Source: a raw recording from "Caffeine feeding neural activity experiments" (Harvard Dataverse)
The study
Five starved, tethered adult female Drosophila were imaged in 4-min trials before, during and after drinking sucrose alone (one fly), or sucrose with 8 mg/ml (one fly) or 40 mg/ml caffeine (three flies), to follow axon activity and behaviour. Trials of one fly are repeated measures; controls are pre-feeding trials and the sucrose-only fly.

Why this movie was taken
It is one post-feeding trial of the 8 mg/ml caffeine + 8 mg/ml sucrose fly, on an air-supported ball, starting 35.5 min after its feeding trial began. No stimulus during the trial is listed. All neurons express GCaMP6f and tdTomato. Top left: two-photon cross-section of the cervical connective, dorsal up (inferred); green GCaMP6f (calcium), magenta tdTomato (anatomy), not motion-corrected. Axons appear as ellipses; paired giant fibres lie at the dorsal midline. About 0.5 µm/px. Top right: motion-corrected GCaMP dF/F (black 0 or less, blue 40%, red 100%, orange 200%, yellow 300%, white 400% or more); F0 is from this trial's dim frames, and residual motion can mimic signal, mainly at edges. Bottom: side camera, head right, scale unknown. 243 frames, 0.986 s each, 0-239.5 s; averaging blurs moving legs and ball, so steps are unresolved.

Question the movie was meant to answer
Does axon activity in the connective change during this trial, where and when, and how does it relate to the fly's movement?

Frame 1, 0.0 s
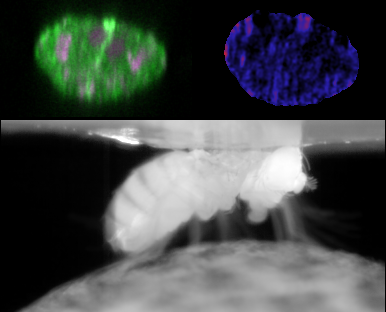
The cervical connective is the fly's neck cable: descending axons carry brain commands to the leg, wing and abdominal circuits of the ventral nerve cord, and ascending axons return movement and body-state signals. Because all neurons express GCaMP6f, this cross-section samples both directions at once, and calcium rises in an axon when spikes open its voltage-gated channels. Caffeine, swallowed with sucrose about 35 min ago, could reach these neurons through the gut and haemolymph. In mammals it mainly blocks adenosine receptors; in flies its wake-promoting effect does not need the one known adenosine receptor and depends on dopamine (PMC4751479). The trial asks whether axon activity now follows behaviour or departs from it.

At the start the fly is moving: its legs and the ball are smeared within one averaged frame, with the forelegs sweeping ahead of the head, so walking is likely, though steps are unresolved. The proboscis is also out. Most axons sit near baseline, under about 40% dF/F, while a dorsal midline bundle and small dorsolateral groups reach roughly 60-70%, perhaps movement-related traffic; the thin rise along the rim could be residual motion. The paired giant fibres, the large escape axons, show as two GCaMP-poor ellipses flanking the midline, with no calcium rise. The abdomen is full and curved down to the ball, consistent with a recent meal.

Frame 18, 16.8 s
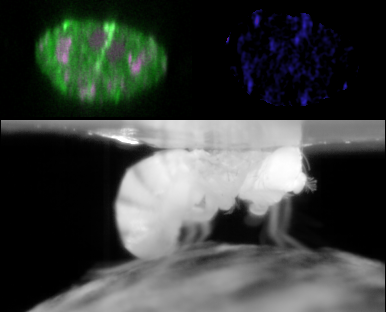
The fly flexes its abdomen within the first 2-3 s, extends its proboscis and stretches its hindlegs backward while the ball keeps turning. It holds this posture to 16.8 s, with the proboscis out from about 4 s onward, so it is probably pushing the ball rather than stepping normally. Flies on a ball are known to push it with their legs (PMC6197219).

Two axon populations part company here. Lateral, ventrolateral and central axons are active at 1-2 s, with the central spot near 100% dF/F, and then fall to about 5% by 5-6 s although the ball still turns fast. A mirrored pair near the dorsal rim, one group on each side, does the opposite: it appears at 3 s as the proboscis emerges, reaches about 150-200% at 4.0 s, and fires again at 8.9-9.9 s and more weakly at 14.8 s. Brighter raw GCaMP at both sites supports real firing. These repeated bursts do not suit a single signal for the abdominal bend; each occurs with the proboscis out, so feeding-movement or pushing traffic is plausible.

The dorsal midline bundle holds at about 30-40% until 11 s and weakens only later, so it does not switch off with the change of posture. The giant fibres stay silent, and nothing here isolates a caffeine effect.

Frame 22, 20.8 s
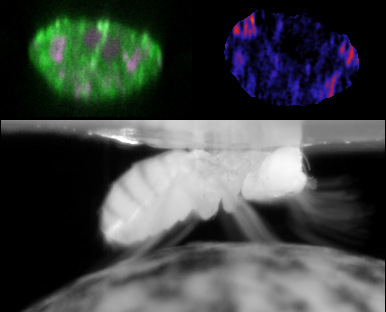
The fly releases its abdominal bend, withdraws its proboscis and shifts into vigorous foreleg movement. The abdomen starts to lift by 17.8 s and keeps straightening to 20.8 s, probably as ventral muscles relax and dorsal muscles pull; the proboscis, still out at 17.8 s, is in by 18.8 s. The ball slows at 18.8 s, with the hindlegs reaching back, then turns again, while the forelegs sweep widely ahead of the head, perhaps reaching or rubbing.

Calcium rises in step: dorsolateral axons on one side brighten by 18.8 s, joined by lateral and ventrolateral axons on the other at 19.8 s, reaching about 100% dF/F or more by 20.8 s. Brighter raw GCaMP there supports real firing, although the connective also shifted, so the rim is less certain. These are not the paired dorsal axons that burst during the bend; that pair is now near baseline.

The newly active axons were quiet while the fly held its bend with the proboscis out, even though the ball moved. They may belong to ordinary walking or carry foreleg-related traffic or posture feedback; pushing with the proboscis extended may switch them off. One-second frames cannot separate these. The midline bundle stays low and the giant fibres silent.

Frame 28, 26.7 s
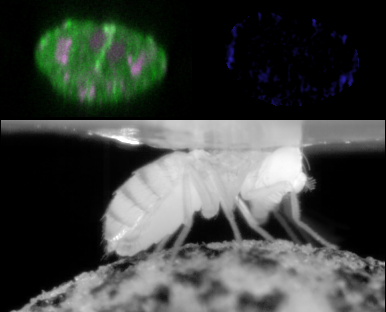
The fly stops walking and settles into a stand, and axon activity falls with it across the connective. The ball blurs with motion at 20.8 s, slows at 21.8 s, turns fast again at 22.8-23.8 s, then stays nearly still. Calcium in the lateral and ventrolateral axons and the interior follows the same course: it dips at 21.8 s, recovers at 22.8-23.8 s and is near baseline by 25.7 s. One dorsolateral group hardly dips, peaks at about 150-170% dF/F at 22.8-23.8 s and takes longer to clear, still near 50% at 25.7 s and about 10% at 26.7 s. This decline over 1-3 s fits spiking stopping and calcium being cleared, and raw GCaMP also dims.

The forelegs sweep through the 21.8 s pause and still move, held ahead of the head, at 25.7 s, when most calcium is already low. My foreleg explanation therefore weakens. Walking-related commands or feedback fit better. The weak signal across the interior fades too, suggesting a shared movement or arousal state.

By 26.7 s the forelegs are planted, the abdomen tip has lowered toward the ball and the proboscis has come out. Faint lateral and ventrolateral spots appear on opposite sides, and the giant fibres remain silent.

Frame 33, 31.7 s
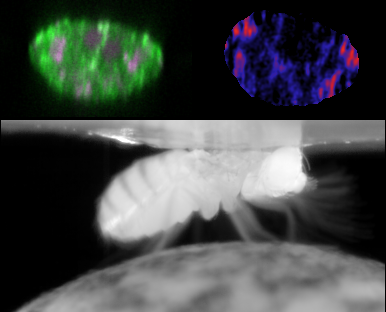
The fly goes from standing to walking, and axons across the connective become active again. It stands still at 27.7 s with its forelegs planted and proboscis out, and calcium is near baseline apart from small lateral and ventrolateral spots on opposite sides, at about 55-65% dF/F. By 28.7 s the legs and abdomen begin to move and the spots are slightly stronger; at 29.7 s, with movement under way and the proboscis withdrawn, they are gone. They therefore look more like a standing signal than an early start command, although they sit near the edge, where motion can mislead.

From 29.7 s the ball turns and the forelegs sweep ahead of the head. Weak calcium spreads through the interior, and dorsolateral, lateral and ventrolateral axons build to about 100% by 31.7 s. GCaMP6f responds faster than this, so firing probably grows or more axons join. A small central group instead peaks at 29.7-30.7 s and fades while movement continues, suggesting a signal tied to onset.

This second bout, in much the same axons, strengthens the walking-state reading. The abdomen lifts clear of the ball as well, so posture feedback may contribute. The giant fibres stay silent.

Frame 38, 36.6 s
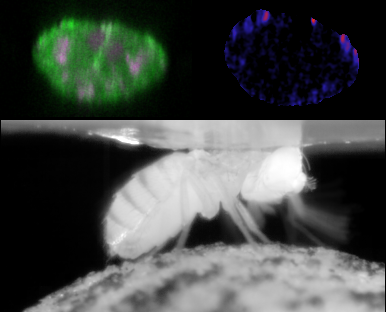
The fly breaks its walk into short bouts, and calcium across the connective follows them almost bout by bout. Walking continues at 32.7 s, nearly stops at 33.6 s, resumes at 34.6 s and stops by 35.6 s, as ball blur shows. Dorsolateral and lateral axons weaken at the first pause, recover to about 100% dF/F with the restart, then fade. One dorsolateral group stays bright at 35.6 s, probably as residual calcium clears, and by 36.6 s the interior is near baseline.

The forelegs keep sweeping below and ahead of the head through both stops while the mid- and hindlegs stand planted, possibly rubbing or searching. Foreleg movement alone therefore does not drive this broad signal, which strengthens the walking-state reading.

At 36.6 s a different set lights up as the walking axons fade: the mirrored pair near the dorsal rim that burst during the first abdominal bend, with small spots at about 70-100%. The fly is standing upright, so this pair does not need a bend. A pale blur below the head could be the proboscis starting to emerge, but a foreleg overlaps it.

The abdomen sinks at each stop and lifts with walking, so posture feedback remains entangled with the walking signal. The giant fibres show no calcium rise.

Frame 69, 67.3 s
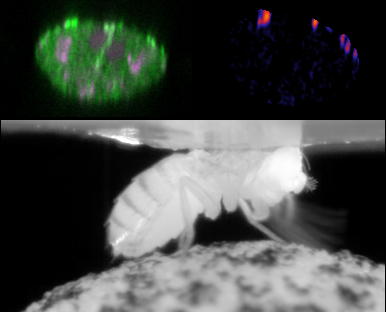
The fly keeps alternating short walks with stands, and its axons fall into distinct sets. In walking bouts (37.6-40.6, 46.5-47.5, 53-57 and 63-65 s) dorsolateral, lateral and ventrolateral axons rise with weak interior calcium. A central spot leads or joins at bout starts (37.6, 46.5, 53.4 and 63.3 s), and the dorsal midline bundle joins strongly only in the fast bout at 55-57 s, peaking near 60-75% dF/F. These walking axons fall toward baseline at most stops, supporting a walking-state signal. At 62.3 s the legs and ball move modestly with calcium near baseline, so slow or brief movement may not recruit them; the proboscis is out then, as it is at several stops (43.5-44.5, 52.5 and 59.4 s).

At 67.3 s the fly stands with its proboscis extended and forelegs sweeping below the head. The mirrored dorsal-rim pair reaches about 100-170% over a silent interior, with a small dorsal spot between them. Brighter raw GCaMP there favours firing over residual motion. This is the pair that burst at 4 s with the proboscis out, so proboscis movement is a better common factor than walking, bending or foreleg rubbing. It stayed dark in the earlier extensions at 44.5, 52.5 and 59.4 s, so extension alone is not enough. The giant fibres stay silent.

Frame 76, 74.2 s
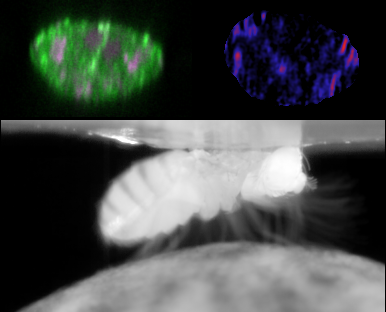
The fly returns from standing to vigorous walking, and its axons switch from the dorsal pair to broad, weaker recruitment. From 67.3 to 70.3 s the fly stands with forelegs sweeping and proboscis out. The dorsal-rim pair strengthens to a peak at 68.3 s, with cores near 220% on one side and 130% on the other, then halves at 69.3 s and is weak by 70.3 s. The proboscis stays out until 71.3 s, so the pair marks the early part of this extension rather than the held posture. A phasic command, adapting feedback or an unresolved series of extensions would all fit. At 72.2 s the proboscis is withdrawn, the forelegs still sweep and the pair is silent, which weakens foreleg rubbing as its cause.

At 71.3 and 73.2 s the legs step and the ball turns moderately with little calcium, supporting the idea that brief or slow movement recruits the walking axons poorly. By 74.2 s ball motion is fast, the abdomen lifts clear, and calcium rises in lateral axons on both sides, a ventrolateral group and through the interior. The central spot also reappears. Vigour, delayed calcium build-up and abdominal posture remain entangled. The giant fibres stay silent.

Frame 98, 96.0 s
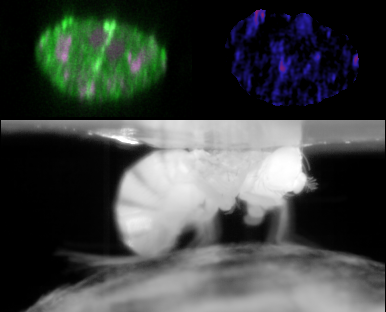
The fly walks vigorously with its abdomen swinging, then settles into a sustained bend, and its axons gradually quieten although the ball keeps turning. The abdomen curls by 80.2 s, lifts at 81-82 s, curls at 84.1 s, lifts again as the fly slows at 87.1 s, and stays curled from about 90 to 96.0 s. Dorsolateral axons peak near 150% dF/F at 82.1 s, while the abdomen is lifted.

One lateral group behaves differently from the rest: it climbs steadily from about 50% at 74 s to an average of 160% at 86.1 s, with a core near 230%. It dips at 91 s just after a brief stand, rebounds to about 110% at 94 s and falls to about 50% by 96.0 s. This slow, one-sided build-up through several abdominal swings does not mark any one bend. A sustained turning or body-posture signal is possible; in other work, left and right descending axons of one walking type fire with turns toward their own side (PMC6197219), but turning cannot be read here.

The central spot is present through most of the walking, so my onset-signal reading now looks doubtful. The dorsal pair rises modestly at 88.1 s with a brief proboscis extension. By 96.0 s the hindlegs stretch backward, the forelegs stand nearly planted and the proboscis is out, so the fly may be pushing rather than stepping. The midline bundle reaches about 50% at 82 and 95 s; the giant fibres stay silent.

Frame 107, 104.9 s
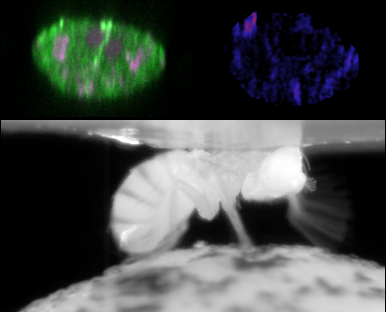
The fly holds its abdominal bend and keeps pushing the ball until 102.9 s, then slows and stops, with its mid- and hindlegs supporting it and its forelegs sweeping ahead of the head by 104.9 s. The proboscis is withdrawn at 97.0-98.0 s, when the central spot and weak interior signal persist, and is out from 99.0 to 103.9 s. As it emerges, the walking axons collapse to baseline at 99.0-100.9 s despite the moving ball, apart from one dorsolateral spot, and return only as weak interior signal. The first bend at 4-17 s was quiet in the same way, with the proboscis out and the hindlegs stretched back. Pushing with the proboscis extended is probably a different motor state from walking, in which the walking command or leg feedback is turned down.

The dorsal midline bundle rises to about 35% at 101.9-103.9 s, but it is nearly dark at 99.0-100.0 s with the proboscis already out and faintly active at 97.0 s with it withdrawn, so it does not simply report the proboscis. The mirrored dorsal pair stays silent throughout, so extension during pushing does not always recruit it.

By 104.9 s the proboscis is in and the bundle has dimmed. As the fly stops, a dorsolateral group brightens, with a ventral spot. The giant fibres stay silent.

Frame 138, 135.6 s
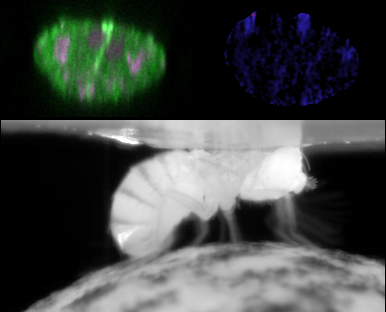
The fly stands, walks, stands again and then settles into a long curled bout, and its walking axons follow until the proboscis comes out. At 105.9-106.9 s it stands with the proboscis extended and calcium near baseline, apart from faint lateral and ventrolateral spots once the forelegs are planted. A walking bout from 108.9 s recruits opposite dorsolateral, lateral and ventrolateral groups at about 70-100% dF/F. At 113.8-115.8 s it stands with forelegs sweeping and the axons fade to baseline, so foreleg movement again fails to predict them.

Walking restarts at 116.8 s and the abdomen curls. The central spot rises first, about 1 s before the other groups, and peaks near 100% at 117.8-118.8 s, as an early walking command or fast leg feedback might. Recruitment lasts to 121.7 s, so bending alone does not quiet these axons. From 122.7 to 125.7 s the proboscis is out, the hindlegs stretch back and the ball still turns, yet the same axons drop to about 5%. They recover partly at 126.7 and 130.6 s with the proboscis in, and drop again at 132.6-134.6 s with it out. This strengthens the view that pushing with the proboscis extended is a separate state.

The midline bundle stays at about 30% from 132.6 to 135.6 s, through extension and withdrawal, so it tracks neither. The fly slows at 135.6 s; the giant fibres stay silent.

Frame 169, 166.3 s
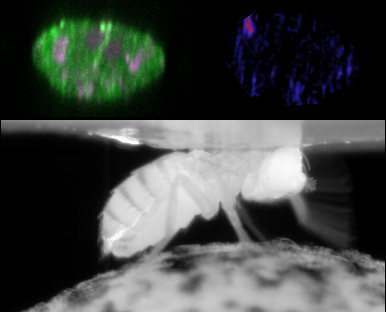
The fly releases its long abdominal bend and walks in bouts between stands, each sustained bout recruiting the same walking axons. Dorsolateral, lateral and ventrolateral groups rise at 138.6, 142.5-143.5, 146.5-148.5 and 157.4-161.3 s, reaching about 70-120% dF/F, and the central spot joins most of these bouts. The abdomen is still curled in the stand at 140.5 s but uncurls as walking restarts at 142.5 s, and recruitment continues, so the bend is not required. At 145.5 s the ball moves fast with weak calcium, but this frame follows a pause with the proboscis out at 144.5 s and comes just before recruitment at 146.5 s. A build-up delay or the proboscis state therefore explains it without breaking the link to walking.

The proboscis is out at 149.4-152.4 s as the fly stops; calcium falls to baseline and the midline bundle only flickers under 20%.

At 161.3 s the abdomen shifts downward as the fly slows, and dorsal rim axons on both sides begin to rise. At 162.3 s the fly stands, the proboscis swings out below the head, and the mirrored dorsal pair peaks with cores near 100% and 160%, while the interior is silent. The same pairing of events was seen at 4 and 68 s. It has gone by 164.3 s. At 166.3 s a different dorsolateral group is active alone while the forelegs sweep. The giant fibres stay silent.

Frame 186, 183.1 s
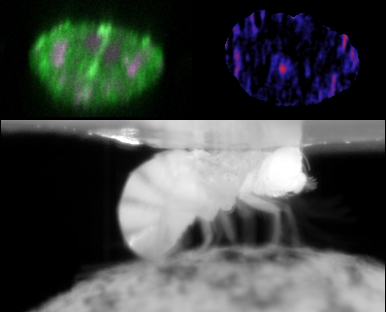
The fly stands for about 7 s with its proboscis out, then curls its abdomen and walks, and axon activity rises mainly with the walking. In a brief fast bout at 169.2-170.2 s a dorsolateral group reaches about 100% dF/F and the central spot rises from about 40% to about 90% at its core. It then stands from 172.2 to 179.1 s with the proboscis out throughout, reaching full extension at 177-179 s.

While the forelegs sweep, to 175.2 s, calcium is near baseline. From 176.2 s the forelegs are planted, and at 177-179 s small lateral and ventrolateral spots appear on opposite sides at about 40-60%, as they did in the quiet stand near 28 s. This suggests a signal of full rest or leg loading rather than of the proboscis, which was already out. The midline bundle stays dark, and the mirrored dorsal pair shows at most a brief, weak rise at 176.2-177.2 s, so a held extension does not drive either.

The abdomen starts curling at 180.1 s as the stance spots vanish. At 181.1 s walking begins, the proboscis is in, and the central spot returns at about 65%, ahead of most other groups. By 183.1 s the curl is tight, the legs are stepping, and central, lateral and ventrolateral axons reach about 70-90% over a weakly active interior. The central spot again fits a walking command or leg feedback. The giant fibres stay silent.

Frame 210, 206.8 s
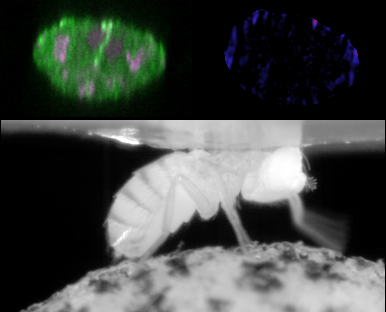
The fly drives the ball from 183.1 to 203.9 s, mostly curled, and its walking axons fall quiet when the proboscis comes out, then rebound as it is withdrawn. During fast movement at 187-189 s a dorsolateral group and the opposite lateral group reach about 150% dF/F, and the midline bundle about 50%, with the proboscis withdrawn. The abdomen lifts briefly at 188 and 194 s. Activity dips at 191.0 s and rebounds at 194-195 s together with the central spot.

The proboscis is out from 196.9 to 203.9 s while the hindlegs stretch backward and the ball still turns fast. The walking axons fade over about 3 s, from about 60% to near baseline, and stay there to 202.9 s. The mirrored dorsal pair rises modestly instead, to about 50% at 197.9 s. This repeats the quiet pushing seen near 100 and 124 s, so the proboscis-out push looks like a recurring state in which walking traffic is low, rather than adaptation during one long bout.

At 203.9-204.9 s the hindlegs come in, the abdomen uncurls and the forelegs sweep; the proboscis is in by 204.9 s. Dorsolateral, lateral and ventrolateral axons jump to about 85-110% within 2 s, an echo of the bend release at 18-21 s. By 206.8 s the fly stands with its forelegs sweeping and calcium low. The giant fibres stay silent.

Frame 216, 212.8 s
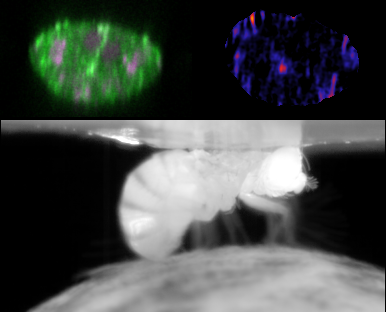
The fly goes from standing to sustained walking with a tightly curled abdomen, and selected axons are recruited over about 2 s. While it stands at 207.8 s, the proboscis extends with both the midline bundle and the mirrored dorsal pair dark, so extension alone recruits neither. The ball then turns at moderate speed at 208.8 s and slows by 209.8 s, yet calcium stays near baseline, supporting the idea that brief movement recruits the walking axons poorly.

From 210.8 s the ball turns fast, the abdomen begins to curl and the central spot returns faintly. The abdomen swings further at 211.8 s, with the proboscis now withdrawn, when a dorsolateral group reaches about 170% dF/F. By 212.8 s the central spot reaches about 100%, opposite lateral and ventrolateral groups about 70%, and raw GCaMP is brighter centrally and dorsolaterally.

This repeats the sequence near 181 s. The central spot also appeared with the abdomen lifted, so stepping probably explains it better than bending; the rim groups may carry either, with residual motion possible. The giant fibres stay silent.

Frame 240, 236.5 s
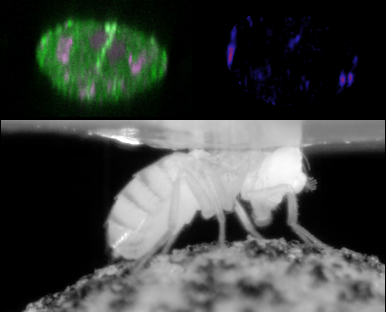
The fly walks curled, pushes with its proboscis out, walks again and finally settles into a stand, while its axons pass through distinct patterns. The central spot and lateral groups persist during fast walking to 216.7 s. From 217.7 s the proboscis emerges and the hindlegs reach far back. By 218.7 s the walking axons and central spot have fallen to near baseline, although the ball still turns. In their place the mirrored dorsal pair fires strongly on both sides from 218.7 to 221.7 s, with cores up to about 200% dF/F, over a nearly silent interior. Brighter raw GCaMP there supports real firing. It fades by 223.7 s as the proboscis is withdrawn and the central spot returns.

The same exchange occurred at 4 s, and the pair also rose with the proboscis out while the fly stood at 68 and 162 s. A pushing or proboscis-linked signal is therefore likely. In other work a dorsal pair of ascending axons fires together when flies push down on the ball (PMC6197219), and other ascending axons follow trains of proboscis extensions (PMC10076225); this movie cannot name the cells.

In fast movement at 227.6-228.6 s the midline bundle reaches about 40-50% with only weak walking traffic. By 232.6-233.6 s the abdomen has straightened and lifted, the forelegs sweep ahead, and lateral, dorsolateral and ventral axons reach about 70-130%. At 236.5 s the legs are planted, the proboscis is out and calcium is near baseline, leaving small lateral and ventrolateral groups that may carry postural traffic. The giant fibres stay silent.

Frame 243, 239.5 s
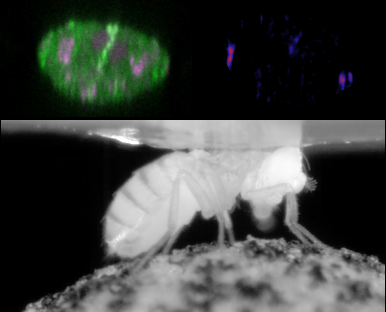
The fly keeps standing to the end of the trial, and a few axons stay active while the rest go quiet. The ball barely moves, the forelegs and hindlegs stay planted and the proboscis stays out; one leg, probably the far midleg, steps back at about 237.5 s, with no matching broad calcium rise. The weak interior signal fades further, but the lateral group and the opposite ventrolateral pair hold steady at about 60-80% dF/F.

GCaMP6f signal would normally decay well within these 3 s, so leftover calcium from walking is unlikely. Continued firing for stance fits better. The same spots appeared near 28, 107 and 178 s, each time with the ball still and the forelegs planted, and they were absent in stands with sweeping forelegs. Similar offsets of the connective occurred in moving frames without these spots, so an offset alone is an unlikely source, though they lie close to the edge. In other work some ascending neurons fire during rest, perhaps by sampling the muscle tone that holds posture (PMC10076225); leg-load feedback or a standing command are alternatives. The proboscis was also out on each of these occasions, but it was often out without the spots.

The midline bundle shows only a faint, steady signal and the mirrored dorsal pair is dark, so a held extension drives neither. The giant fibres stay silent to the end.

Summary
The neck connective carries descending commands and ascending feedback; GCaMP reports calcium entering its axons as they spike. The fly alternated walking, standing and pushing the ball with its abdomen curled, and three sets of axons followed different parts of this behaviour. A walking set (dorsolateral, lateral and ventrolateral groups, a central spot and weak interior signal) rose to about 70-170% dF/F in many walking bouts (19-25, 30-36, 55-57, 74-95, 108-113, 117-122, 138-149, 157-161, 183-196, 204.9, 211-217 and 232-235 s) and mostly cleared within 1-3 s of stopping.

A mirrored pair near the dorsal rim burst at 4, 9, 15, 68, 162 and 219-222 s, with cores up to about 200%, each time with the proboscis out. Small lateral and ventrolateral spots stayed on in still stands with planted forelegs (27-29, 107, 177-179 and 236-239 s). The midline bundle rose mainly during fast ball motion, but not reliably. The giant fibres showed no calcium rise.

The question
Activity clearly changes and is strongly tied to behaviour. Walking is the main partner: the walking groups average about 40% when the ball moves with the proboscis in. They fall to about 5-10% when the fly pushes with its proboscis out and hindlegs stretched back, although the ball still turns (4-18, 99-104, 123-126, 133-135, 198-203 and 219-223 s). Ball motion alone is therefore a poor guide. Abdominal bending is not decisive, because curled walking at 117-122 s recruits these axons. Proboscis, hindleg posture and neck movement change together, one-second averages cannot establish cause, and residual motion leaves rim signals less certain. No connective-wide wave appeared, but within-trial F0 would hide sustained elevation. A caffeine effect cannot be isolated from this trial: the sucrose-only fly, 10 min after its feeding trial began, also shows walking-locked activity in similar peripheral groups, and extends its proboscis in stands.

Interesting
1. A central axon spot rises at or about 1 s before the other walking groups in several bouts (29.7, 116.8 and 181.1 s) and is lost in proboscis-out pushing. It could carry a descending drive or leg feedback. Good confidence in recurrence, low in function. Test: image descending and ascending lines separately with fast leg tracking, then silence candidate neurons.

2. The dorsal-rim pair fires with the proboscis out but is silent in many other extensions (52.5, 99-104, 207.8 and 236-239 s). It may report pushing, a train of extensions or a phasic command; known candidates are ascending axons active when flies push on the ball (PMC6197219) or extend the proboscis repeatedly (PMC10076225). Good confidence in the bursts, low in identity. Test: image those cell types with faster proboscis and leg tracking.

3. Lateral and ventrolateral axons on opposite sides stay active only in still stands with planted forelegs. This may be a rest or leg-load signal; similar connective offsets without these spots argue against a simple offset artefact. Moderate confidence. Test: correct GCaMP with tdTomato, then remove the ball or silence leg load sensors.

